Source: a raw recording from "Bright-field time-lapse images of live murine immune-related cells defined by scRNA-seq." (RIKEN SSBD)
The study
The depositors filmed single live mouse cells without labels, isolated each with an automated cell picker and profiled it by single-cell RNA sequencing, which gave its type. One set covers three lines (T cell, leukemia, hematopoietic progenitor), the other primary blood CD4+ T, CD8+ T and B cells.

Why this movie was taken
It is one recording of many, made to pair images of living cells with a sequencing-based identity; it was not chosen for any event. This cell was assigned to the T cell line; the three lines were apparently imaged as a mixture (inferred from the file name). Greyscale bright field, Nikon Ti2-E inverted microscope, 20x objective, one focal plane; brightness is optical contrast and depends on focus, not a reporter. There are 30 frames, 1 min apart, 0 to 29 min. No treatment or control is recorded; medium, temperature and substrate are unknown. The field is a 32 x 32 µm crop, apparently re-centred on the cell in each frame, so travel cannot be read. Frames were enlarged 4x from 100 x 100 px (0.08 µm per pixel as shown; original sampling 0.32 µm), with fixed contrast and no averaging.

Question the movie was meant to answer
What do the outline, size and internal texture of this unlabelled cell look like over 29 min, and do they change?

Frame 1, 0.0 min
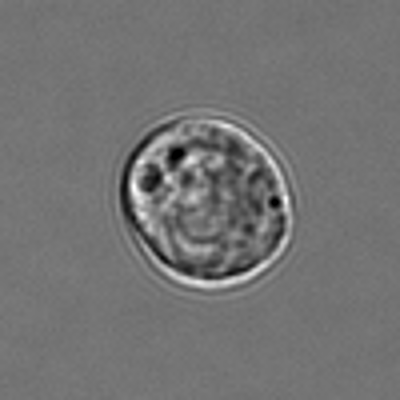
This is a single mouse cell of a T cell line, a proliferating lymphoid cell that normally grows in suspension. Under its plasma membrane, a thin actomyosin cortex holds tension against the internal pressure and keeps such cells round, unless actin polymerisation or local cortical weakening pushes out a protrusion or bleb. A large nucleus usually fills much of the interior, leaving limited cytoplasm for mitochondria, endolysosomes and lipid droplets. No stimulus is recorded, so the movie probes the cell's unprompted behaviour: whether its cortex, size and organelles hold steady or rearrange over 29 min.

At the start the cell is rounded but oblong, about 12 by 14 µm, with two straighter flanks and a bulging end. It is larger than a resting blood T cell (about 7 µm for human cells, and near 11 µm once activated, from volumes in [PMC10225623]), in keeping with a cycling line. Its membrane looks continuous, with no distinct bleb or trailing uropod. Uneven cortical tension could give this shape, but one flank has a dark edge where the rest is bright and may lie at another height, so the cell could also be tilted. The cytoplasm holds several compact, strongly refracting bodies, two large ones clustered near one side and a small one against the opposite membrane, probably lipid droplets, lysosomes or vacuoles. A curved internal boundary may be part of the nuclear envelope or a nucleolar edge, but one unlabelled focal plane cannot settle that. The cell appears intact, though a single frame cannot prove viability.

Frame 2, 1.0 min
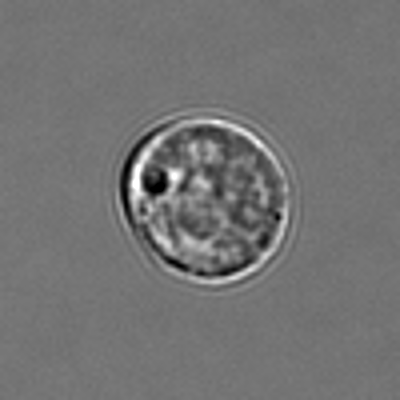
The cell's cortex has pulled its outline closer to a circle, and its cytoplasm has rearranged within a minute. The slight flank bulge has flattened while the diameter stays near 13 µm, so cortical tension has probably evened out with little change in volume; a small roll of the cell could also turn the bulge out of profile.

Inside, one of the two large refracting bodies stays near its original place and now has stronger contrast, while its neighbour is no longer distinct. The small body by the opposite membrane appears about 1 µm further along the cortex, with a second compact body now close to it. Microtubule motors can carry lysosomes or droplets that far in seconds, but tumbling or a focus shift would also swap bodies in and out of view, so fusion of the two large ones cannot be claimed. The curved internal boundary has become less clear, which leaves its identity as nuclear envelope or nucleolar edge unsupported.

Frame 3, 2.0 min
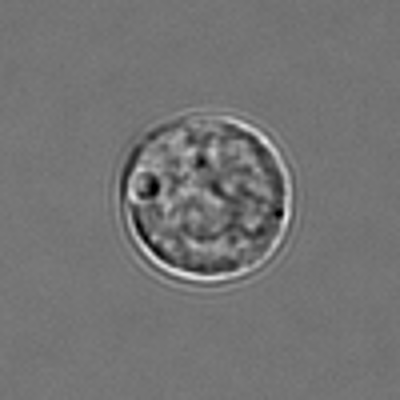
The T cell becomes rounder and keeps its profile size steady while organelles keep shifting inside. The outline is now almost circular, still about 13 µm across, with no bleb or protrusion. This fits a suspended, unpolarised cell under fairly even cortical tension rather than one preparing to crawl, though neither tension nor cell height is reported here.

The large refracting body has moved roughly 0.5 µm and now lies against the membrane. It shows a paler interior with a dark inner crescent, as a vacuole or droplet would at a different focal height; nothing shows it emptying or being released. The small body on the opposite side holds its place, perhaps confined near the cortex, so simple rotation of the whole cell within the image plane is unlikely. A compact spot has appeared deeper inside, by transport or by entering focus.

The curved internal boundary is visible again, bordering a rounded region about 4 µm wide. Its earlier fading was therefore probably focal, and it may belong to the nucleus or a nucleolus.

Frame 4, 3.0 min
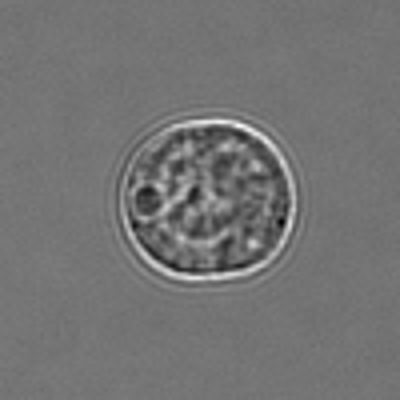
The T cell has become oblong, probably because its cortex is pulling less evenly. It has shortened to about 12.5 µm along one axis and lengthened to nearly 14 µm along the other, with two opposite sides slightly flattened. Its projected area is nearly unchanged, so this looks more like a shape change than swelling or shrinkage. Fluctuating actomyosin tension could produce it, as could a slightly oblong cell rolling. No bleb, leading edge or uropod has formed, so it is not evidence of polarisation.

The large refracting body has shifted roughly 0.7 µm along the membrane, while the small body opposite has kept nearly the same place relative to the cell, which again argues against simple in-plane rotation. The large body is now an evenly dark disc about 2 µm across with a bright rim. It is therefore a discrete round vacuole or droplet, and its earlier crescent was probably an effect of focus. The curved internal boundary persists, now sharper, which supports a real structure, perhaps nuclear. The deeper spots cannot be matched reliably between frames.

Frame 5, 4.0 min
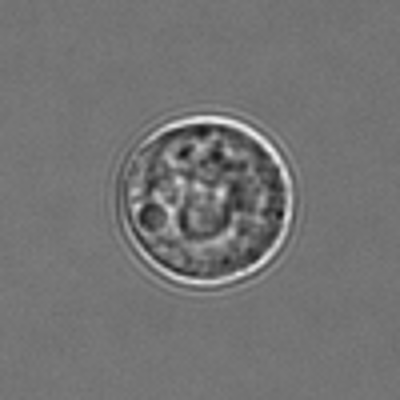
The T cell turns within the image plane as its outline returns nearly to a circle. The profile is about 13 µm across with almost the same projected area, so the elongation at 3 min was a reversible fluctuation or a roll, with no sign of polarisation.

The large round body has moved about 1.4 µm around the periphery, some 17°, while remaining about 2 µm wide, so it is a persistent organelle that is neither growing nor emptying. The mottled texture in the rest of the cell turns by about 20° in the same sense, so whole-cell rotation explains most of the body's movement and dedicated transport need not be invoked. The small body opposite follows by only about 7°; it may be held near the cortex or the cell may also be tilting.

The curved boundary now encloses more of a compartment about 4 µm wide. That seems small for an entire lymphoid nucleus; a nuclear lobe, large nucleolus or vacuole remains possible. Several compact bodies have become distinct between it and the nearby cortex, either carried there or brought into focus.

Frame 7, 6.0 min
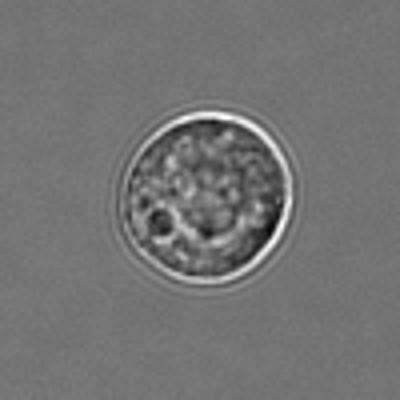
The T cell is probably turning slowly while its cortex deforms locally without a lasting change in volume. By 5 min the large round body and the small body across the cell had both advanced about 10° around the periphery in the same sense, which supports whole-cell rotation more strongly than the earlier notes did. The large body then moves only slightly more, remaining about 2 µm wide, with a smaller body beside it.

One flank became flatter at 5 min, meeting the neighbouring cortex at a blunt corner; the corner has softened but some flattening remains. The cell is still about 13.5 µm across, so uneven cortical tension or an altered profile from tumbling could explain this. There is no bleb or uropod.

The curved boundary enclosed about 3 µm at 5 min and now borders a mottled region about 5 µm wide. A nuclear section with nucleoli or chromatin is plausible, but focus and tilt could produce the apparent size change. The earlier cluster of compact bodies is no longer distinct, perhaps having left the focal plane.

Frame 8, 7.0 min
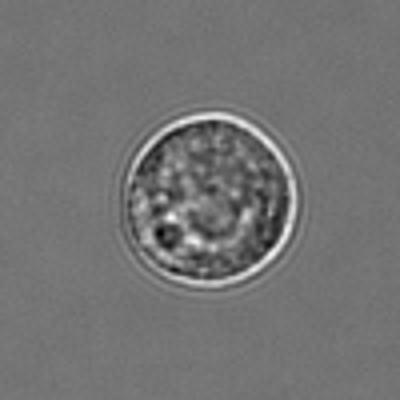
The T cell probably keeps turning slowly, with its outline steady and its membrane continuous, while individual organelles shift by different amounts. The large round body has moved about 0.9 µm, roughly 10° around the periphery at nearly the same depth from the membrane. The right-hand limb of the curved boundary has turned only about half as far in the same sense. The smaller body beside the large one now seems to lie deeper, and its old counterpart near the opposite cortex cannot be matched confidently. Rotation alone therefore does not account for everything; tumbling or motor-driven transport probably adds to it.

The large body is still about 2 µm wide, and its newly uneven interior is as likely to reflect focal height as altered contents. The curved boundary now cradles a rounded region of about 3.5 µm, down from the 5 µm mottled area at 6 min, so the earlier enlargement was probably a matter of focus or tilt and not nuclear growth. The cell remains roughly 13.5 µm across with no protrusion.

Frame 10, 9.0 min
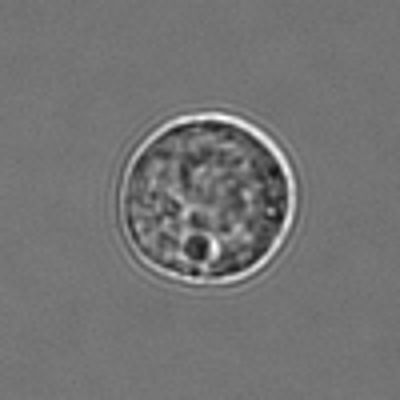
The cell's interior turns again by 9 min, and its large round organelle turns with it after first running ahead. The body swept about 40° in two minutes, staying near 2 µm wide and about 4 µm from the cell's centre. By 8 min it had moved about 20° while the texture elsewhere in the cell turned little, so local transport, cytoplasmic flow or tilting could have carried it. By 9 min it moved about 20° again, and this time the rest of the interior turned some 15–20° in the same sense, so rotation of the cell accounts for most of that step. A small body near the opposite cortex lagged, at about 7°, which suggests some tumbling as well.

A highly refracting spot ahead of the large body became a crescent against its edge. A small organelle may have met it, but the body's own refracting rim could look the same, so docking or fusion cannot be claimed.

The curved boundary framed a region about 4 µm wide at 8 min, then became indistinct by 9 min, more likely by tilting out of focus than by nuclear breakdown. The outline stays near 13.5 µm, slightly flattened beside the large body, with no bleb or uropod.

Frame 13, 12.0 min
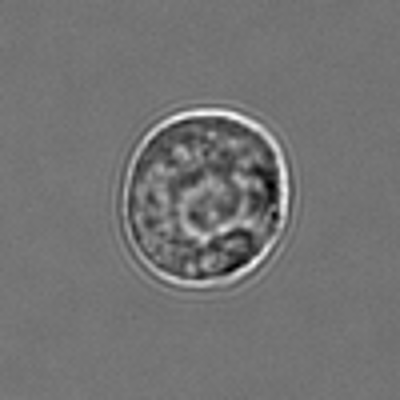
The T cell is again deforming with little change in profile area, while the turning of its interior slows. The interior texture turned about 8° by 10 min and only about 4° by 11 min; by 12 min it can no longer be matched. The flank nearest the approaching round body has flattened since 11 min, so the cell now measures about 13 by 14 µm. Locally raised cortical tension or a tumbling oblong cell could do this; there is still no bleb or uropod. Compact bodies have become prominent beneath that flank, but whether they were carried there or came into focus is unclear.

The large round body lost its dark-disc appearance by 10 min. A small ring-like body lay just ahead of its old place at 11 min, and by 12 min an elongated, dark-edged structure over 3 µm long sits further round in the same sense. It may be the same organelle tilted, or several overlapping; growth or fusion cannot be claimed.

The curved boundary returned at 10 min, faded, and is now almost a complete ring about 5 µm wide around mottled contents. Its return supports defocus rather than nuclear breakdown at 9 min, though nuclear section and large nucleolus both remain possible.

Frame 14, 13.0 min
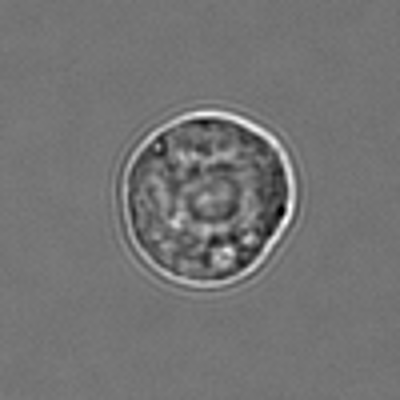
The T cell's outline is now uneven at several points, probably through local differences in cortical tension. The flank that flattened at 12 min has relaxed outward into a broad, shallow bulge, while the membrane on either side of it has straightened, one side slightly dented. The cell has widened by about 0.5 µm across the bulge and kept its length in the other direction, with profile area almost unchanged, so the change is mostly one of shape. The interior turned very little meanwhile, so rotation in the image plane does not explain the new profile. Actomyosin contraction beside the bulge could squeeze cytoplasm into it, though tumbling could also bring a different profile into view. The bulge is too broad and shallow to call a bleb.

The elongated dark-edged structure is gone. In its region lie two separate, strongly refracting bodies, the larger about 1.5 µm across, so overlapping organelles are now likelier than fusion or growth. A small ring-like body has appeared near the opposite cortex; it cannot be matched to any seen earlier.

The bright ring has given way to a dark-rimmed disc about 4 µm wide within a paler zone. Reversed rim contrast suggests a focal shift; a large nucleolus inside a wider nucleus is plausible but unproven.

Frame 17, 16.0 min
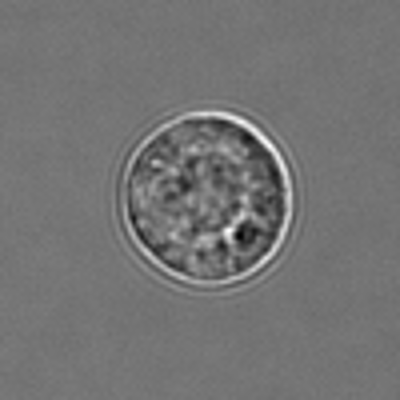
The T cell's outline carries a bulge part of the way around the cell and then evens out. The broad bulge of 13 min is followed by one about 20° further round at 14 min and by a rounded shoulder, roughly an eighth of a turn from the start, at 15 min, with a shallow dent beside it; by 16 min the cell is nearly round again at about 13.5 µm. The interior texture hardly turned by 14 min and only about 10° by 15 min, so in-plane rotation explains only a small part of this. A travelling zone of contraction or cortical weakness is now likelier than rolling. Cortical contraction waves are known in cultured cells, oocytes and mouse embryos, where they recur every 80–150 s [PMC8982894], too fast for one frame per minute to follow. Separate local fluctuations or tumbling therefore remain possible, and no stable front or uropod forms.

The two refracting bodies change contrast, and a dark disc about 2 µm wide stands out at 16 min, about 4 µm from the centre. Its size and depth match the earlier large organelle, probably back in focus. The curved boundary spans about 5 µm at 15 min, then fades as it has before, so nuclear breakdown need not be invoked.

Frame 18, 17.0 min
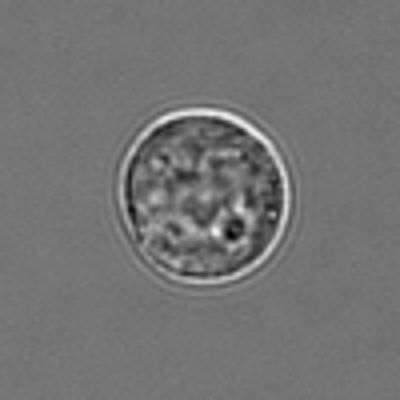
The T cell keeps its profile size nearly steady while its large organelle moves inward. The dark body shifts about 0.7 µm, mostly toward the cell centre (from about 4 to 3.5 µm away), and turns only slightly around it. In-plane rotation cannot change that distance; microtubule transport, cytoplasmic flow or tilting of the cell could. The dark body now has a crisp dark rim, a paler core and an apparent width of about 1.6 µm. A small focal change explains this better than emptying, and the bright spot beside it travels along without merging.

The outline stays near 13.5 µm, with two opposite flanks slightly straighter and blunt corners between them. Cortical tension is therefore probably still uneven. One corner lies about 40° beyond the 15 min shoulder, in the direction the bulge had been moving, so the same deformation might be continuing weakly; because the outline was almost even at 16 min, the link is only a guess. A tiny body appears near the cortex and the interior looks coarser, both possibly from refocusing; no closed nuclear boundary can be traced.

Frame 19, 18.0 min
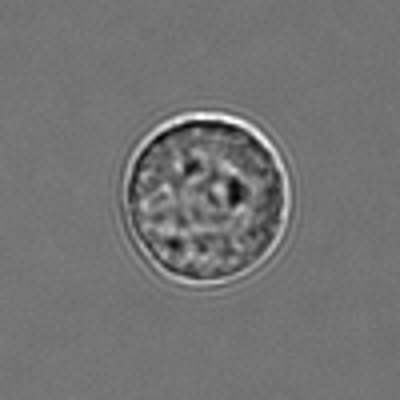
The T cell shows a different view of its interior this minute while its outline evens out. The straighter flanks have rounded off, leaving the cell about 13.2 by 13.7 µm. The slight drop in apparent size is too small to claim water loss, and no bleb or uropod has formed.

If the dark body is the same organelle, it has moved about 3 µm, from about 3.5 to just over 2 µm from the cell centre, with a pale spot still on its inner side. Motor transport or cytoplasmic flow could cover that distance in a minute. However, the interior texture as a whole no longer matches that of the minute before at any rotation, and the dark inner rim of the cell has thickened along its upper side, so a tilt or focus change is at least as likely, and this may be another body brought into view. The round, pale-cored profile is now a solid, elongated one about 1.8 µm long, as tilt or focus could also produce. A second dark body has become prominent nearer the top of the cell; whether it arrived there or came into focus is unclear. The tiny body near the cortex is no longer distinct, and no closed nuclear boundary can be traced.

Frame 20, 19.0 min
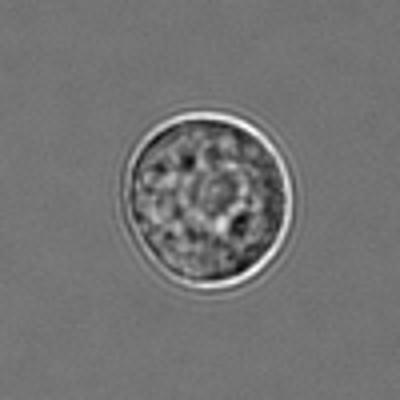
The cell's large dark organelle and its pale companion are back near the place they held at 17 min, so whatever displaced them at 18 min was brief. From the 18 min position they would have moved about 2.5 µm, swinging roughly 50° back around the centre, from about 2.4 to just over 3 µm away. They now lie within about 1 µm of their 17 min site, and the dark body near the top has moved only about 0.5 µm. In-plane rotation of the whole cell cannot explain this. An out-and-back trip along microtubules is possible at that speed, but a momentary tilt, or a different body coming into focus at 18 min, is simpler; sustained directed transport is not supported.

A rounded compartment about 4.5 µm wide, with a darker core, is now clear where the pair had been, and the pair sits just outside its edge. The pair may have lain above or below it before, or the compartment may have come into focus. Its repeated return fits a lasting structure, perhaps a nuclear region or large nucleolus. The dark organelle again shows a paler core, so its solid look at 18 min was probably focus or tilt.

The cortex has straightened along the lower left flank, leaving the cell about 13 by 14 µm: a mild shape change without a bleb, uropod or clear change in profile area.

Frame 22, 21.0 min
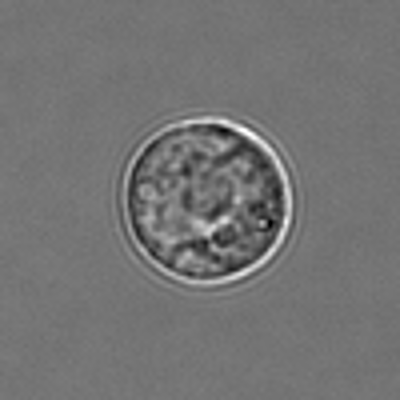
The T cell's outline returns nearly to a circle while its large organelle slows and stays close beside the central compartment. The cell is mildly angular along its upper flanks at 20 min, then measures about 13 µm both ways. The slight loss of profile area is too small to claim water loss, and no bleb or uropod has formed.

The large organelle covers about 1.3 µm by 20 min and then less than 0.5 µm, circling just over 3 µm from the cell's centre. The rest of the interior turns slowly the other way, about 6° each minute, and a pale vesicle near the left cortex drifts in that same opposite sense. Rigid in-plane rotation therefore cannot explain the organelle's path; tumbling, cytoplasmic flow or transport could. The organelle's ring-like profile at 20 min softens to a dark disc, probably through focus.

The compartment remains about 4 µm wide, its rim now broken, which supports a lasting structure but not its identity. A dark line about 3 µm long now lies between it and the upper right cortex: perhaps a mitochondrion or membrane fold. A refracting body near the right cortex is also newly distinct, carried there or brought into focus.

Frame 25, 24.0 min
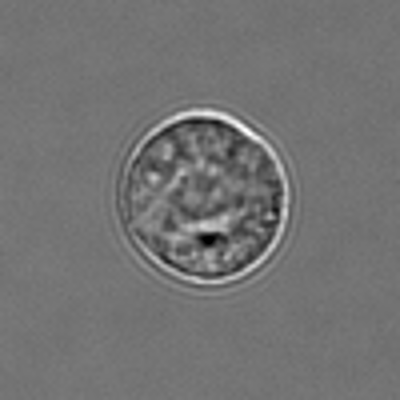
The T cell's outline goes through another round of mild deformation while its interior rocks forward and back. A blunt corner forms on the right flank at 22 min and the lower left flank straightens by 23 min. By 24 min a shallow dent lies across the upper right flank beside a broad cap. The cell, now about 13 by 13.7 µm, stays within its earlier size range. Local contraction could push cytoplasm into the cap, but there is no clear stepwise travel, bleb or uropod.

The interior texture turns about 15° by 23 min, then about 12° back by 24 min. This reversal suits a loosely held cell swaying in the medium, although active flow inside could look alike. The body near the right cortex shows little net turn, in keeping with such rocking.

At 23 min the central ring, about 3.6 µm wide, sits inside a wider zone about 7 µm across with a partial pale border. That strengthens the reading of a large nucleolus within a nucleus, though tilt blurs both by 24 min. The pale line now reaching the lower left cortex could be a membrane fold or part of the nuclear edge.

The large organelle's ring-like profile gives way to a dark streak, then a compact, very dark body about 1 µm from its 21 min position. If it is the same organelle, focus probably explains the contrast.

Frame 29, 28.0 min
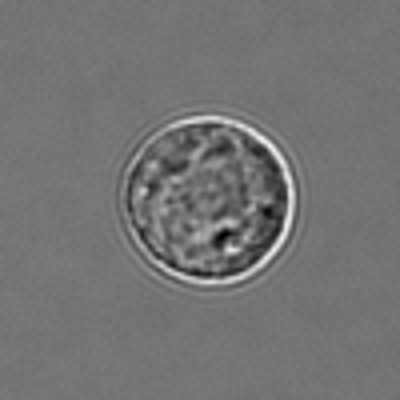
The T cell's cortex relaxes the dent and restores a nearly round cell without a clear volume change. The upper right dent becomes a flattened flank with a blunt corner at 25 min, rounds by 26 min and, after slight straightening at 27 min, leaves a profile about 13.4 µm across. The deformation fades in place, which favours a local easing of cortical tension, though tumbling remains possible. It gives no support here for the travelling deformation suggested at 16 min.

The large organelle probably stays beside the central compartment, about 3–3.5 µm from the cell centre. At 25 min the dark streak contains two bodies, so overlap may explain some earlier elongation. The dark body lies further round at 26 min, then back by 27 min, showing no sustained directed transport. Its ring-like profile at 27 min suggests a focal change.

The central compartment is again a disc about 4 µm wide at 27 min before blurring into mottled texture. Its return supports a lasting structure, possibly a nucleolus. The pale line to the lower left cortex has gone, leaving its identity open.

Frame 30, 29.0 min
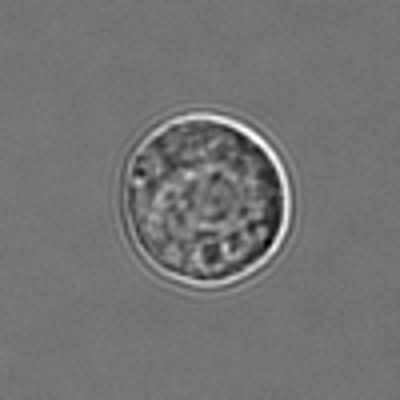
The T cell ends the recording intact, its outline deforming mildly while its interior again turns slightly, now in the opposite sense to the turning of the first ten minutes. The outline lengthens from nearly round to about 13 by 13.6 µm, with straighter upper flanks. Profile area hardly changes, so uneven tension or tumbling is likelier than swelling.

The large organelle, if correctly followed, turns about 12° and moves outward, from just over 3 to about 4.3 µm from the cell centre. It is again a rounded disc about 1.7 µm wide, so its very dark, irregular look at 28 min was probably focus or tilt. A bright body near the left cortex turns about 8° and the rest of the interior about 6° in the same sense, consistent with some whole-cell rotation; the outward move must come from tilt, flow or transport. The central compartment returns as a faint ring about 4 µm wide, possibly a nucleolus.

Over 29 min, shape fluctuations came and went without lasting polarisation, blebbing, division or clear change in profile area. Internal texture changed most, and rotation back and forth accounts for part of that, but without labels or depth, transport cannot be fully separated from tumbling.

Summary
A T-line cell in suspension stays round because its actomyosin cortex and membrane contain its internal pressure, while its organelles can move beneath. This cell remained intact and about 13–14 µm across for 29 min. Its outline repeatedly lost and regained evenness: oblong at the start, nearly round at 2 and 4 min, elongated at 3 and 12 min, bulged and dented at 13 min, round again by 21 min, dented at 24 min, and mildly elongated at 29 min. Local changes in contractility probably drove this, although tumbling could contribute.

The interior changed more, partly because the whole cell turned. Between 3 and 11 min the internal texture rotated in one sense, by up to about 20° in a minute, and a round body about 2 µm wide, possibly a vacuole, lysosome or lipid droplet, was carried around the periphery largely with it. Later the interior rocked back and forth. The body lost its distinct form at 10 min, so the dark body followed from 16 min is only probably the same organelle. A central compartment about 4 µm wide came and went, probably through focus. No bleb, stable front, uropod or division appeared.

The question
The movie answers this partly. Outline and size are clear: the cell is rounded, about 13–14 µm across, and changes shape mildly and reversibly; from 2 min on its projected area stays within about 6% (compare 4, 13, 21, 24 and 29 min). True volume was not measured, since cell height is unknown. Internal texture is granular, with dark and bright refracting bodies around a recurring central disc or ring (4, 13, 19 and 29 min), and it changes almost every minute. Some of that is rotation of the cell; how the rest divides between organelle transport, tilt and focus cannot be told. Two other T-line cells filmed the same way bracket this one: one stayed almost perfectly circular and the other bent and lobed throughout. Mild deformation is therefore within the line's range, but so few cells cannot show which features distinguish it from the other lines.

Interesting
1. The cortex deforms without the cell polarising. The bulge moved about an eighth of a turn between 13 and 15 min while the interior turned only about 10°, so it could be a travelling zone of contraction; the 24 min dent faded in place. I am moderately confident of local deformation and unsure of travel. Travelling cortical waves in mouse embryos recur every 80–150 s [PMC8982894], too fast for one frame per minute. Imaging F-actin and myosin every few seconds in 3D, with and without ROCK or myosin inhibition, would test it.

2. The large organelle mostly turns with the rest of the cell (3–4 and 8–9 min), so much of its movement needs no motor. It moves independently in places: ahead of its surroundings at 7–8 min and against them at 19–20 min. The jump at 18 min reversed within a minute while the whole interior looked different, so it was probably a tilt or another body in focus. I have moderate confidence in the rotation and low confidence in transport. Lysosome and lipid-droplet dyes with z-stacks, a nuclear reference and nocodazole would identify the body and its drive.

3. The central compartment keeps returning at about 4 µm, and at 23 min lies within a wider zone about 7 µm across. A similar ring appears at times in another cell of the line. It could be a large nucleolus, as in cells making many ribosomes. Persistence is fairly likely, identity uncertain. A DNA dye with fibrillarin or nucleophosmin labelling would settle it.

